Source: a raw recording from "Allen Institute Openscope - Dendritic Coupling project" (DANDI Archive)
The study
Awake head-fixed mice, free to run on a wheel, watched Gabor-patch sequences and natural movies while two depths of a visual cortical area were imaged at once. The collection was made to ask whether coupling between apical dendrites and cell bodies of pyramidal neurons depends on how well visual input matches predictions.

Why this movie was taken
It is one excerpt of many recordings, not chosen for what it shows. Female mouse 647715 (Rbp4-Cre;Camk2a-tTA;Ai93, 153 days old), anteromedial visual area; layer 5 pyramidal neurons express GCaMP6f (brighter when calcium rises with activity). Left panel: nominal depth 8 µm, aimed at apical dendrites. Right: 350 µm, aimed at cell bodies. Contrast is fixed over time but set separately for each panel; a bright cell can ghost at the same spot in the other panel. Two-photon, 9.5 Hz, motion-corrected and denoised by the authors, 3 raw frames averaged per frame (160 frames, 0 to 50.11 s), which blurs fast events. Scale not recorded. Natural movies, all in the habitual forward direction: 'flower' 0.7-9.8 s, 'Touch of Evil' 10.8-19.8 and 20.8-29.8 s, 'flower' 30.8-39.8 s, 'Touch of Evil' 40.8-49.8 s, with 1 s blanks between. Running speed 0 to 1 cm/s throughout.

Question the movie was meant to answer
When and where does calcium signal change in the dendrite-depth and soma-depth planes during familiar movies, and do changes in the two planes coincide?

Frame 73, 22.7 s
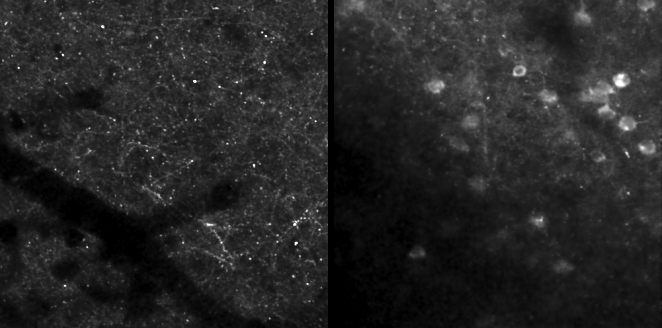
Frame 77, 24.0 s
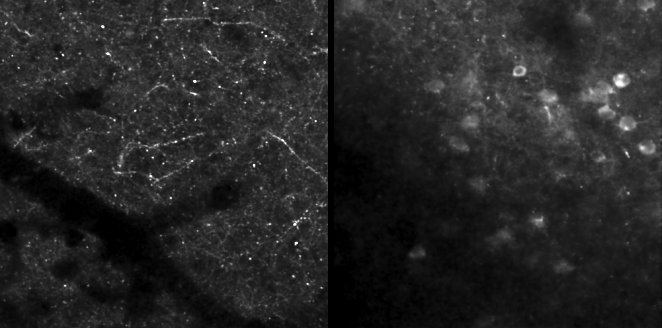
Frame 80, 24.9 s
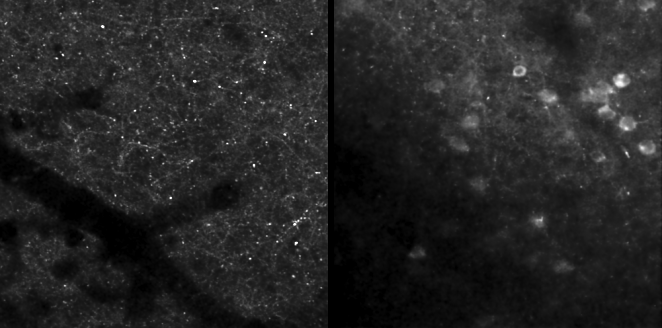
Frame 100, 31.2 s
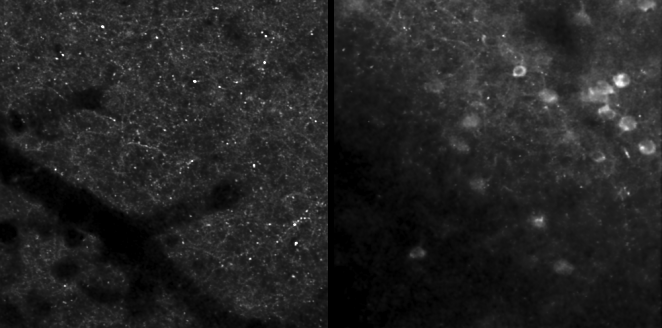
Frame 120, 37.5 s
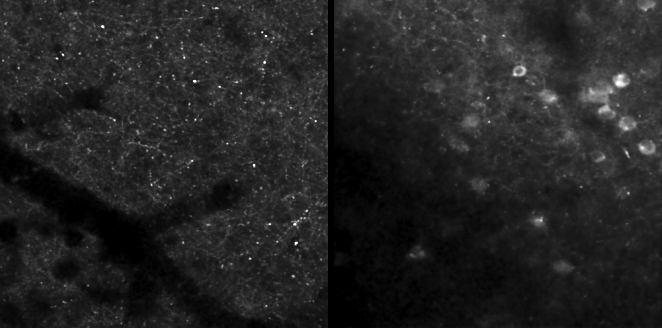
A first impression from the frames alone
A cluster neuron climbs late in every showing of one clip. Seen: signal in the upper right of the cluster climbs to a peak about 9 s into all three 'Touch of Evil' showings (19.5-19.9, about 30.0, 49.8 s) and does not do so late in either flower showing. Each rise starts before the blank. Inference: visually timed drive, or a response to a late stretch of the clip; anticipation of the ending is also conceivable because the clips are familiar. Three showings and selection from many cells make this a candidate only.

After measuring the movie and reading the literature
One neuron peaks late in a repeated film
In one mouse watching short films, one nerve cell brightened in the last two seconds of the same film all three times it was shown and late in neither showing of another film, most simply because it responds to pictures near that film's end, an already well-known kind of response.

What could not be tested comes first: there are no eye data, film frames or reversed showings here, and the one repeat available, a single showing two days earlier, had no late rise, although the cell was dim there and beside an active neighbour.

The cell-body plane holds a tight cluster of layer 5 neurons. Two upper-right shapes, called a triangle and a dome by the first reader, rise and fall together here (r = 0.96) and in a Gabor session (r = 0.97). They are most likely one cell body.

That one cell, in one mouse and one session, does what was reported. In 3 of 3 'Touch of Evil' showings it brightens from about 7 s, peaks at 8.7-9.1 s and falls as the film ends; in 0 of 2 flower showings does it rise late. Unclipped pixels agree. The three showings correlate at 0.89-0.96. Rotating each showing, and allowing for choice among 31 regions, chance matched this in 1 of 500 draws and shifted traces in 0 of 5000.

Several measurements limit the claim. The cell was equally bright 2-4 s into the first flower clip, which the second did not repeat, and fired early in the third 'Touch of Evil'. With three showings against two, film selectivity is weakly tested. A left-hand neighbour fires at the end of the third showing, but the cell had risen before that; regression on neighbours nevertheless leaves that showing weakest. Most important, a displacement of under 0.1 pixel in the dendrite panel tracks the cell (r = -0.48), with the same sign late in all three showings, and removing displacement lowers the correlations to 0.51, 0.45 and 0.86. So small a shift should not itself brighten one soma by a third, but it may mark a shared change of behaviour.

Could processing make it? Averaging three frames (0.3 s) blurs onset and fall but cannot build a two-second rise in only one film; the authors' denoising might smooth the edges. The 50 s excerpt matters more, because it leaves only three showings (inference).

The simplest account is drive by late images (about 65%). A general timer should also appear in flower and does not. A clip-specific expectation remains possible. The phenomenon is ordinary: nearly all LGN, V1 and AM-PM neurons have preferred film segments (PMC10619982), and V1 cells show episodes stable in time but variable in gain with the same source film (PMC8397750). No paper on this dataset was found. What is new is one more example.

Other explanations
1) Behaviour or arousal at the same clip time (gaze, pupil, posture), about 20%. For: left-panel vertical displacement measured away from the cluster correlates with the dome at -0.48 and shifts the same way late in all three ToE showings (-0.05, -0.05, -0.09 px) and the other way in both flower showings; a bright punctum at (306,116) has the same sign pattern (late minus middle +0.20, +0.12, +0.09 in ToE; -0.14, -0.10 in flower). Against: the displacement trace itself repeats poorly (r 0.05, 0.84, 0.24), running is near 0, most neighbouring somata do not follow. After regressing out all displacement the correlations drop to 0.51, 0.45, 0.86, so a shared behavioural cause is not excluded.
2) Chance bursts plus selection, about 8%. For: bursts elsewhere. Against: 1 of 500 and 0 of 5000.
3) Anticipation of the ending or elapsed-time ramp, about 5%. Against: no late rise in the equally long flower clip. A clip-specific expectation is not excluded.
4) Bleed-through from neighbours, about 1% as the whole cause. The left cell fires only from 8.7 s in ToE 3; the lower cell is flat at 7.3-8.4 s (0.03, -0.01, 0.04). Against my reading: regressing out neighbours removes most of showing 3 (late residual 26 of raw units), though those regressors contain spill-over from the cell.
5) Motion or display as direct cause, about 1%: shifts below 0.1 px cannot plausibly give a 30-45% rise confined to one soma (inference). The matching left-panel signal (r = 0.89, slope 0.17) is best read as crosstalk.

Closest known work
Nearest: PMC10619982 (opened, passages): movie-fields in mice watching an Allen Brain Observatory film; 97% of LGN, V1 and AM-PM neurons tuned to film segments, several fields per visual cell, durations 0.02-20 s. Same: repeated activity at one film segment, in an area group including AM. Differs: here one identified-layer GCaMP6f cell, 9 s clip, three showings. Left as new: only this example.
PMC8397750 (opened, passages): mouse V1, 30 s Touch of Evil clip, 30 repeats; episodes fixed in clip time, unstable in gain across weeks. Same source film and episodic timing; differs in area and clip length.
PMC8397766 (opened, passages): same film in V1; reliability varies among cells and responses drift across sessions.
PMC13496207 (opened, passages): ramps before predictable stimuli in medial visual and parietal cortex attributed to intrinsic timing, not prediction; layer 2/3, 0.2 s stimuli.
PMC10860604 (opened, searched only) and PMC10192216 (not opened): sister OpenScope data on soma and dendrite.

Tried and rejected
Display clipping as cause: rejected, unclipped pixels agree. Duplicate frames or large motion: rejected. Generic end-of-film or 10 s rhythm: no late peak in either flower clip. Panel-wide brightening: not seen. Local neuropil does rise late in ToE (+7, +1, +10 of about 675 raw units), about 1%, too small for a 30-45% change. Two separate somata: rejected. Apical partner in the left panel: only a strong same-spot ghost; other left spots had weak changes and no null was run. Other late elements: the punctum (r 0.87, 0.61, 0.75), identity unknown; the bright bar at the top also runs higher late in all ToE but in flower 2 as well and is not clip-locked (r 0.45, -0.40, -0.25). Late ToE cells in another mouse: 2 of 93 ROIs (two showings) and 1 of 66 (one showing), no null, not counted.

